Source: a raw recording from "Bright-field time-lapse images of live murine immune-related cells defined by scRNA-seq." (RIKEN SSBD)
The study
Single live mouse cells were filmed without labels, then isolated by an automated cell picker and profiled by single-cell RNA sequencing, which gave each cell its type. One set covers three cell lines (T cell, leukemia, hematopoietic progenitor); another covers primary blood CD4+ T, CD8+ T and B cells.

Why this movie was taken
It is one of many recordings pairing a cell's bright-field appearance over time with its sequencing-defined type; it was not chosen for a particular event. It shows one cell assigned to the T cell line, apparently imaged in a mixture of the three lines (inferred from the file name). Greyscale transmitted light, one focal plane, Nikon Ti2-E, 20x objective; brightness is optical contrast and depends on focus, not a reporter. 30 frames, 1 min apart, 0 to 29 min. The field is 32 x 32 µm, enlarged 4x from 100 x 100 pixels (0.08 µm per pixel as shown), so fine detail is limited. The crop appears re-centred on the cell in each frame (inferred), so travel cannot be read. No treatment, stimulus or control is recorded; medium, temperature and substrate are unknown.

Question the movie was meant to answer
What do the outline, surface and internal texture of this cell look like over 29 min, and do they change?

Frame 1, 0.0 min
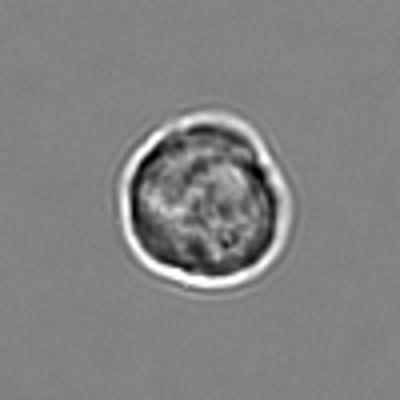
This is a single mouse lymphoid cell, assigned to the T cell line by its RNA profile and resting alone in medium. Its parts are a plasma membrane over a thin actin-myosin cortex, a large nucleus, and cytoplasm containing mitochondria, vesicles and granules. In lymphocytes generally, cortical tension rounds an unattached cell, while local actin assembly or weakening of the cortex pushes out ruffles, blebs or a leading edge; a proliferating line is also larger than a resting blood T cell. The recording asks how stable this outline and interior are over half an hour without a known stimulus, so that appearance can be paired with the transcriptome.

At the start the cell is rounded and apparently intact, about 12–13 µm across, with a continuous, sharply refracting edge. The cortex is not evenly rounded: one side carries a broad, low bulge, bounded by a shallow notch where the edge bends inward, which could be a mild protrusion or a resting irregularity. There is no uropod or long projection, so the cell is not polarised for crawling. The interior is mottled, with a smoother rounded area that may be part of the nucleus and a small, strongly contrasting granule, probably a vesicle or lipid droplet. Without a label, neither identity is certain.

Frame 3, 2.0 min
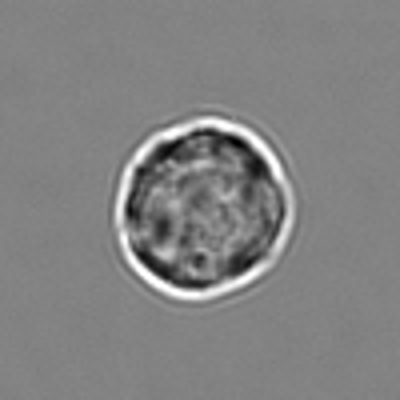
The cell probably turns by about 50° in the first minute, carrying its low bulge round with it, and then begins to reshape its surface. Between 0 and 1 min the outline, the internal mottling and a dark granule, which shifts by about 3 µm, all move round the cell in the same sense. The bulge and the notch beside it are therefore largely old features in a new place, although the notch has also become shallower. A loosely attached cell can be rolled by fluid flow or by its own surface activity, and nothing here separates the two.

From 1 to 2 min no such turn is evident, yet the outline becomes gently angular, with low corners in new places. In lymphocytes generally, local actin assembly and myosin contraction keep shifting tension around the cortex, raising and flattening such shallow bulges; that probably happens here. None grows into a leading edge or uropod. By 2 min a broad, finer-textured central region, possibly nucleus, is ringed by coarser cytoplasm, which organelle movement, tilt or a focus shift could each have revealed. The cell stays similar in size, with an intact edge.

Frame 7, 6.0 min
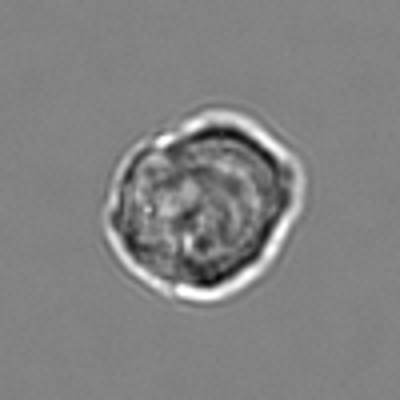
The cell's surface activity is stronger than the shallow fluctuations seen before: it now pushes out and withdraws whole lobes within about a minute. By 3 min one pole swells into a broad shoulder with a pinched flank, and by 4 min the cell is compact again. At 5 min a smooth pocket lifts off the side, with a pale, granule-poor crescent between its outer edge and a darker inner boundary. That resembles a bleb, where cytoplasmic pressure probably pushes membrane out over a locally weak or detached cortex; a ruffle seen edge-on is the main alternative.

By 6 min a wider lobe occupies that side, set off by notches at both ends and containing textured cytoplasm, while a blunt corner with a small clear rim projects opposite. The first pocket may have widened and filled, but one-minute sampling can't show this, and rolling could contribute. Protrusions on opposing sides argue against a settled crawling axis. The cell otherwise looks intact, with no sign of collapse or fragmentation.

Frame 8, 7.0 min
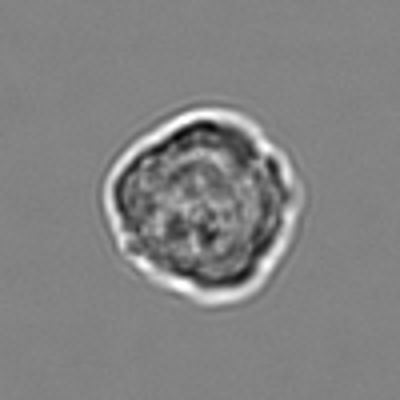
The cell has evened out one side while its cortex becomes uneven elsewhere, so the surface activity is moving around rather than settling at one pole. The wide lobe of 6 min is no longer distinct: the notch at its upper end has filled out, and that flank has a smooth, continuous dark rim. Its outer edge has hardly drawn in, so the lobe seems to have merged with the cell body rather than simply retracted. In blebbing cells generally, actin reassembles under the bulged membrane within a minute or two and restores tension, which probably contributes here. On the opposite flank, a new notch bounds a low lobe with a darker boundary inside its edge, possibly another bleb or a fold.

A pale arc now caps a rounded central area that could be nucleus. A paired bright and dark granule stays in nearly the same place below it, which argues against a large in-plane turn of the whole cell, though tilting or a focus shift remains possible. The cell still has no leading edge or uropod.

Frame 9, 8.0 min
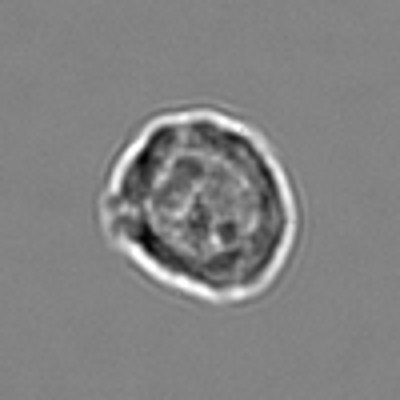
The cell has reversed its surface activity within a minute, smoothing the flank that was notched and pushing out a small new protrusion opposite. The notch and low lobe of 7 min have gone, leaving an even edge, so that lobe was short-lived whether it was a bleb or a fold. The new protrusion is narrow, about 3 µm wide at its base. It interrupts the strongly refracting rim and holds pale spots between darker patches, so it is probably thin or out of focus. It could be a small bleb over a local cortical gap or a ruffle seen edge-on. It arises near the shallow notch that was already there, possibly a weak spot in the cortex.

The pale arc now continues as a nearly complete ring, 8–9 µm across, around the central region. This strengthens the nuclear reading, and the darker patches inside could be nucleoli or dense chromatin. A similar granule pair lies within the ring in projection, so it may sit above or below the nucleus. A focus shift could also have revealed this boundary.

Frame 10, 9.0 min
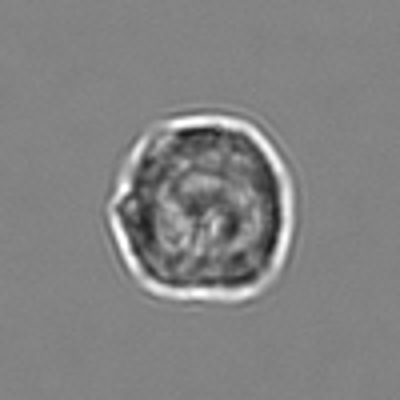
The cell has drawn most of its small protrusion back into a continuous edge, leaving a pointed corner with a shallow notch on one side. The refracting rim, broken there at 8 min, now runs around the tip, and a pale spot remains just inside. A bleb being pulled in as actin and myosin rebuild under its membrane would fit, as would a folding ruffle. A thin flap moving back into focus could also restore the rim, so the cortical repair is a guess. Because the corner sits where the protrusion was, this patch of surface probably stays mechanically distinct for at least a minute. The rest of the outline shifts too: the flank below the corner fills out and the base flattens, with little change in overall size.

The ring around the presumed nucleus is now broken and less distinct, so its outline remains uncertain. The granule pair persists nearby, again arguing against a large in-plane turn, though tilt or a focus shift could reorder the texture.

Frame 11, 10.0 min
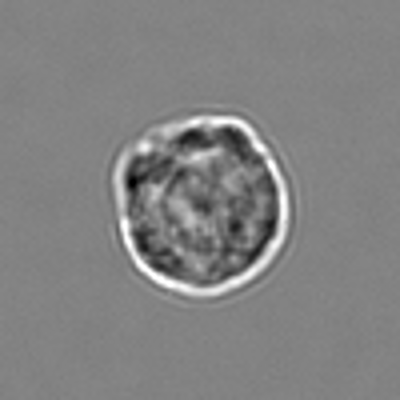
The cell has absorbed the pointed corner into a smooth flank and shifted its surface activity about 5 µm around the margin, to a broad shoulder. There the refracting rim turns pale and uneven around a bright spot, and next to it dark pockets lie between the outer edge and a pale inner band. The shoulder is probably a low bleb or a fold of membrane, where cytoplasm presses against a locally weakened or detached cortex; a ruffle tilted out of focus could look the same. Beyond it, a slight indentation sets off another blunt corner, while the base, flat at 9 min, is rounded again, so tension has probably redistributed around the cortex.

The corner's disappearance limits the mechanically distinct patch I suggested to a minute or two. The dark granule keeps its place although its bright partner has faded, so a large in-plane turn is unlikely to have carried the corner to the shoulder. A partial dark arc still borders the presumed nucleus.

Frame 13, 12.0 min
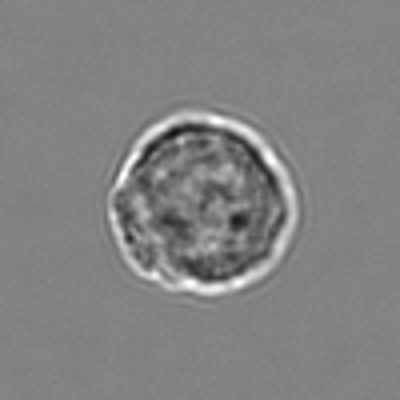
The cell has given up its upper shoulder and moved its surface activity to the lower flank, again within about a minute. By 11 min the shoulder is replaced by a continuous rim, and the lower edge is drawn into corners, one enclosing a pale, granule-poor pocket. At 12 min a notch and a small clear blister, 2–3 µm wide, sit close to that corner. Beside them a broad lobe, about 7 µm along the margin, holds textured cytoplasm.

The clear blister would fit a fresh bleb, with fluid pushing membrane off a weakened cortex, while the organelle-filled lobe is probably an older or wider bulge; overlapping membrane folds could look similar. A pale line inside the opposite flank may be another fold or detached cortex.

The dark granule again keeps its place, so a large in-plane turn is unlikely. The presumed nuclear outline is no longer clear, perhaps through a focus shift, which the broader rim also suggests. No lasting front or rear has formed.

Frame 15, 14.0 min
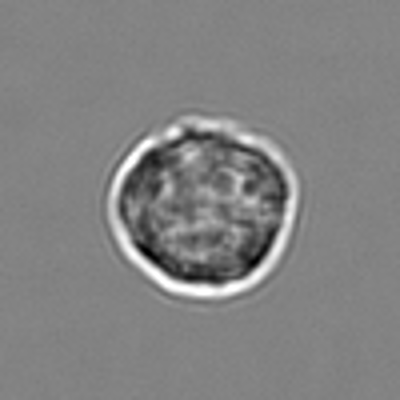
The cell drew its lower lobe back into a compact outline and, within about a minute, raised a low cap about 5 µm wide at the opposite margin. At 13 min it was slightly elongated, with a broad, texture-filled lobe at its lower pole between two notches. By 14 min that side is smooth, as if cortical tension has been restored. The new cap has a pale, uneven rim outside a dark boundary, so it is probably a shallow bleb or a ruffle.

Before this, the cell may have turned. Between 12 and 13 min the dark granule, if it is the same one, shifted about 3 µm, and the notches bounding the lobe moved around the margin in the same direction. An in-plane turn of roughly 50° would explain both, but the outline as a whole does not follow it, so the turn is only a possibility; independent organelle movement and fresh protrusion also fit. From 13 to 14 min the granule hardly moves, so turning alone cannot explain why the lobe disappeared.

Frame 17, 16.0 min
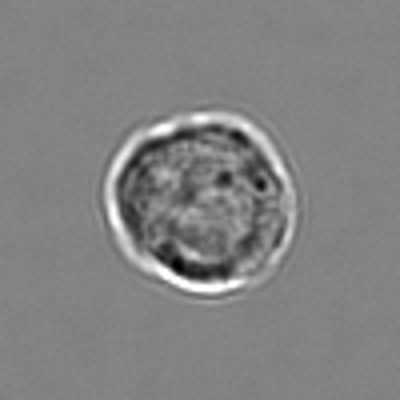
The cell has smoothed its upper cap into a continuous dome by 15 min, then loosened the lower flank on another side by 16 min. Along about 8 µm of that flank the refracting rim turns thin and pale. A mottled band up to about 3 µm deep separates it from a dark inner boundary. This is probably a broad, shallow bleb or a fold into which cytoplasm has moved, like the texture-filled lobes at 6 and 12 min. The inner line could be the old cortex or just the edge of denser cytoplasm, and tilt or focus could exaggerate it.

Two dark granules, sharper than at 14 min, stay within about 1 µm of their earlier places, so an in-plane turn did not carry the old cap to the new site. A pale arc persists under a rounded central area from 15 to 16 min, possibly part of the nuclear edge. Activity still shifts around the cell without a lasting front.

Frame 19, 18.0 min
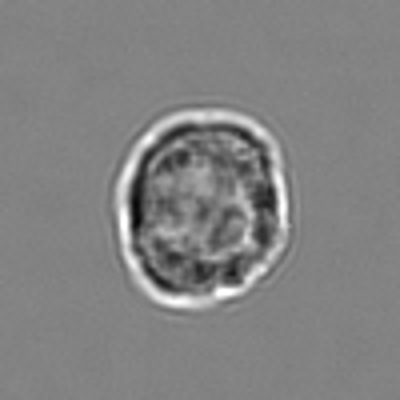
The cell keeps its flank loosened for another minute, then re-forms a firm edge there as it lengthens. At 17 min the refracting rim is still thin and pale over about as much of the flank as at 16 min, roughly 7 µm, with a small corner at its lower end. By 18 min a stronger rim runs along most of that flank, leaving a low corner and a nearby notch. Cortical actin and myosin rebuilding tension would fit, though tilt or focus could also restore the rim. By then the cell is nearly 20% longer than wide, having narrowed by almost 1 µm while lengthening by about as much, but it forms no uropod or leading edge.

The interior probably turns. From 16 to 17 min the two dark granules shift round the cell by roughly 15–30°. From 17 to 18 min, if the same structures are followed, they continue that way, and a pale-rimmed oval, about 4–5 µm long, moves in the same sense. The corner does not clearly follow.

The oval appears where the pale arc lay at 16 min; if they are the same structure, that arc was too small to be the whole nuclear edge. It could be a nuclear lobe, a large nucleolus or a vacuole.

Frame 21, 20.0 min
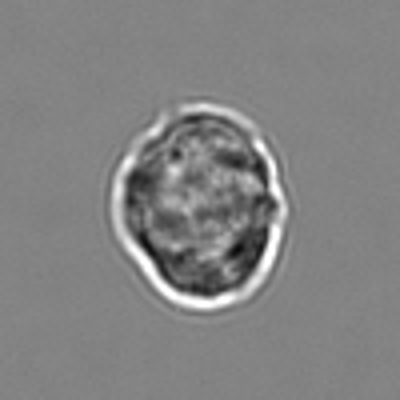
The cell has resolved its lower flank and moved its surface activity to two new sites. At 19 min its lower pole is drawn to a blunt point and the nearby notch is nearly gone. By 20 min the pole is a smooth, strongly refracting curve, as if cortical tension were restored there. Meanwhile a shallow indentation on one side flank at 19 min gives way to a corner 1–2 µm high containing dark cytoplasm, probably a small bleb or fold. Across the upper margin, the rim is notched and pale, and a thin inner arc could be detached cortex or overlapping membrane. The cell remains slightly elongated, without a uropod or lasting leading edge.

The dark granule stays within about 1 µm, so the modest turn suggested earlier did not clearly continue. At 19 min the oval darkens beside a second dark patch, both between pale arcs about 8 µm apart. They could be nucleoli or nuclear lobes, which makes a vacuole less likely, but the oval and arcs are indistinct by 20 min, perhaps through tilt or focus.

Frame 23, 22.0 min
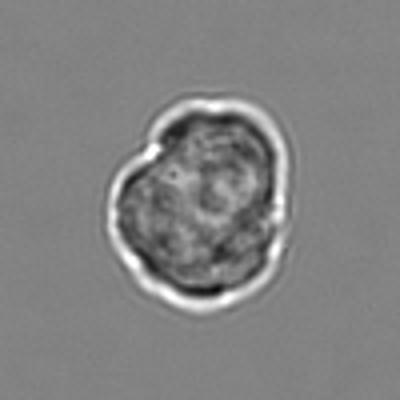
The cell has lengthened further and now folds more deeply, with one end set off as a broad lobe. Its long axis reaches about 16.4 µm at 22 min while its width hardly changes, leaving it about 20% longer than wide, with the axis in much the same direction as at 20 min. By 21 min the notched upper margin has a continuous rim and the side corner is nearly flush, but the outline is angular and the lower pole is briefly pinched into a lobe. By 22 min that pinch has largely filled out, while a sharp notch a little under 1 µm deep indents the opposite shoulder. Local cortical contraction could pull the edge in there as cytoplasm fills the lobe, though a bulge growing beside a fixed point would look similar.

The far side of the lobe meets a pale, broken rim close to the 20 min corner, so that patch may have stayed weak. No furrow crosses the cell, so this is not evidence of division.

A pale-edged area about 5 µm across, with dark patches, lies in and below the lobe, possibly part of the nucleus. The dark granule, if the same, shifts under 2 µm, so a large in-plane turn is unlikely.

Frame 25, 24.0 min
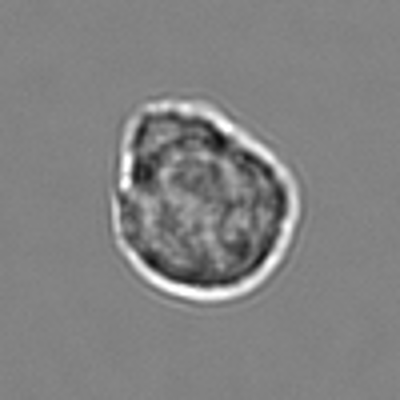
The cell keeps the lobe that formed at 22 min while repairing the loosened flank opposite its notch. At 23 min the notch is shallower, and the pale patch near the 20 min corner has spread into a thin-rimmed bulge about 5 µm long with bright spots beneath it. This is probably a shallow bleb or fold at the suspected weak site. By 24 min a continuous rim covers that region, as if the cortex had rebuilt, though a focus shift could restore it too.

Between 23 and 24 min the notch, the lobe's far corner and the straight flank beyond all swing about 30° in the same sense, so the cell probably turned in plane. The lobe would then be a persisting one, now blunter, making the cell teardrop-shaped. Its pale pocket lies outside a dark arc, perhaps old cortex or a fold. Beneath, a pale arc caps a rounded area that could be nucleus. The dark granule can no longer be followed, and one lobe lasting two minutes does not establish a crawling front.

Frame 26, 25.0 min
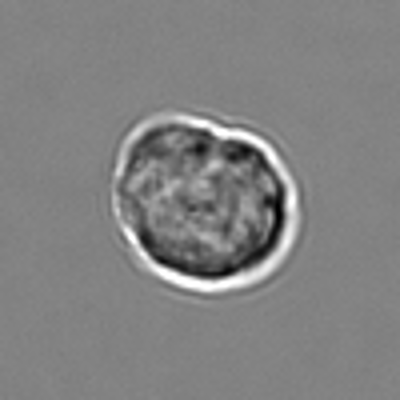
The cell shortens its lobe and loses the teardrop shape, but it does not round up. Within a minute the lobe reaches almost 1 µm less far from the cell's centre and becomes a broad rounded shoulder. The long axis falls by just over 1 µm, the cell also narrows slightly, and it stays roughly 15–20% longer than wide. Its projected area drops by about a tenth. Renewed cortical contraction could push the lobe's cytoplasm back; tilting the lobe out of the plane would shrink length and area together and fits as well.

The long axis has swung some 20° further in the sense of the previous minute, but the interior does not confirm another turn. A new notch, under 1 µm deep, forms close to where the lobe met the straight flank and lies between two dark patches, perhaps the pair that bordered this junction at 24 min. If so, they moved only about 1 µm, and the lobe was redistributed along the margin rather than carried round.

On the opposite flank, the old notch has flattened, but the rim there stays thin over a shallow, pale pocket with a dark inner boundary, probably a low bleb or fold. The pale arc over the presumed nucleus is no longer distinct.

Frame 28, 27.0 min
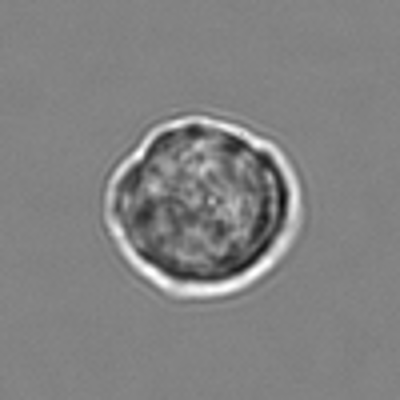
The cell extends its lobed end again, then partly draws it back, while the elongated shape keeps swinging round. By 26 min the shoulder of 25 min is a broad, cytoplasm-filled lobe, and the cell is about 1 µm longer and 20% longer than wide. The lobe points some 25–35° further round. The outline matches closely after a turn of about 25°, with weaker support from the interior, so this is probably the same lobe carried round and lengthened rather than a new one raised from the pale pocket. Tilt could account for some of the lengthening. A sharp, step-like notch marks its lower base, with a pale break in the rim opposite.

By 27 min the step has smoothed and the lobe has narrowed to about 7 µm along the margin, with a new notch at its upper edge; the cell is now less than 10% longer than wide. The paired indentations never deepened into a furrow, so division is not supported.

Inside the opposite flank, a pale line, perhaps a fold or separated cortex, is faint at 26 min and clearer and further round in the same sense by 27 min. Two dark patches on the upper side move only 1–2 µm, so any turn in that minute was modest. A small dark central ring at 26 min, possibly nuclear, is not clear by 27 min.

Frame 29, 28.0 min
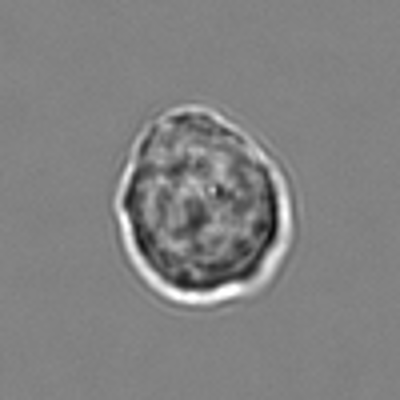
The cell has turned compact again on the flank where its lobe stood and now tapers at an adjacent pole, becoming almost 20% longer than wide. The tapered end is filled with textured cytoplasm beneath a thin rim, so it is not a clear, fresh bleb. It may be the same lobe carried round by an in-plane turn: the pale line inside the opposite flank shifts in the same sense, by roughly 40–50°, and a dark patch near the lobe may do so too. But the lobe would need to move further, about 70°, is broader now, and would have reversed the direction in which the shape had been swinging since 23 min. Reshaping therefore probably accompanied any turn, with cortical contraction squeezing cytoplasm into a new end as the main alternative.

Almost opposite the taper, a new shallow notch indents the margin beside the pale line, perhaps where cortex pulls inward at a fold. The bright–dark granule pair barely moves, but it lies near the cell's centre and cannot rule out turning. No uropod has formed, and one minute of tapering does not establish polarity.

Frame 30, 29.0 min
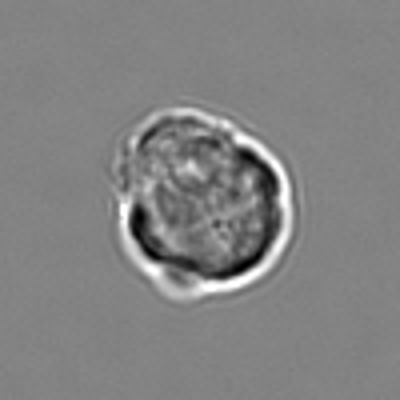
The cell shortens its taper into a broad dome and loosens its surface at two other places, so activity is still moving at the end of the recording. At the pole opposite the dome, a smooth blister about 4 µm wide bulges outside a continuous dark boundary. It holds little texture, so it is probably a fresh bleb, with fluid lifting membrane off the cortex, though a fold could look similar. Beside the dome, the refracting rim breaks into a thin, spotty flap about 4 µm long, perhaps a ruffle or an out-of-focus bleb.

The previous notch and pale line are gone. An in-plane turn could carry that fold to the blister, but the dome does not follow, so local remodelling fits better. Paired granules now lie 2–3 µm away, if they are the same ones, and no nuclear outline is clear.

Over 29 min the outline and texture kept changing while the cell stayed in one piece, without a lasting front, uropod or division furrow. Its projected area rose by more than a quarter to a peak at 22 min, mainly because it lengthened, and ends about 15% above the start; flattening, tilt or unfolded surface could explain this without added volume. Whether this activity is typical of the line cannot be judged from one cell.

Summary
This T-line cell stayed in one piece while its surface was repeatedly pushed out and drawn back. In lymphocytes generally, a contractile actin-myosin cortex holds an unattached cell round; where it weakens or detaches, pressure can lift the membrane into a bleb, and actin assembly can raise ruffles. That balance probably produced the changes here, although neither actin nor myosin was labelled.

The cell began rounded with one low bulge (0 min) and probably turned by about 50° in the first minute. From 3 to 17 min, lobes, small blisters and loosened rims came and went at shifting sites, often within a minute or two: a narrow protrusion at 8 min was mostly withdrawn by 9 min, and a flank loosened at 16 min was re-formed by 18 min. From 18 min the cell was also elongated, by roughly 15–20% through 26 min, while local surface changes continued. Its long axis held its direction until 23 min, then swung by about 90° by 27 min. A lobe that stood out at 22 min made the cell teardrop-shaped at 24 min, shortened at 25 min and probably extended again at 26 min. The cell was less elongated at 27 min, tapered at another pole at 28 min and ended with a dome, a smooth blister and a thin flap (29 min). No lasting front, uropod or division furrow formed.

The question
The movie partly answers the question. It clearly shows that the outline and surface change: the cell is nearly round at 0 min, bears a narrow protrusion at 8 min, a thin-rimmed flank at 16 min, a teardrop lobe at 24 min, and a blister and flap at 29 min. Its width stays about 12.5–14 µm, but its length rises from 13 to over 16 µm at 21–24 min, and its projected area by more than a quarter, before both partly fall back. The internal mottling also changes throughout, with dark granules and, at 8 min, a nearly complete ring that could be nuclear. How much of that change is organelle movement is unclear, because turning, tilt and focus alter the same texture. Travel cannot be read. Two other T-line recordings from the set show similar shifting lobes and loosened rims and one does not, too few to say what is typical of the line.

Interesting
1. The smooth, texture-poor blister at 29 min and the texture-filled lobes at 6 and 16 min could be early and later bleb stages, or different protrusions. In blebbing cells, expansion takes about 10–30 s and retraction 1–2 min [PMC4632591], so one-minute sampling would miss the sequence. Control T cells usually make lamellipodia, and blebbing rises when Arp2/3 is reduced [PMC7028084], so ruffles remain a fair alternative. I am moderately confident that some are blebs, but not of the sequence. Imaging membrane and F-actin every few seconds, with and without myosin or Arp2/3 inhibition, would test this.

2. The cell changed from brief, scattered protrusions to elongation that lasted at least eight minutes, with one lobe that probably persisted from 22 to 26 min. It could be an abortive attempt to polarise, or just slow cortical relaxation; my confidence in polarisation is low because the axis then swung and no uropod formed. Labelling myosin and F-actin on adhesive and non-adhesive substrates, with or without chemokine, would show whether such lobes gain front–rear organisation.

3. The outline and interior turned together at 0–1, 23–24 and, less clearly, 25–26 min, so I am moderately confident that the cell turned intermittently; a turn at 12–13 min is only possible. Fluid flow or surface activity could drive it. Some of the swing from 23 to 27 min may instead be a bulge travelling round the margin: non-adherent *Dictyostelium* shows travelling curvature waves that need myosin II, though about ten times faster [PMC3305346]. Three-dimensional imaging with a nuclear dye and surface-bound beads, alongside fixed cells in the same medium, would separate these.

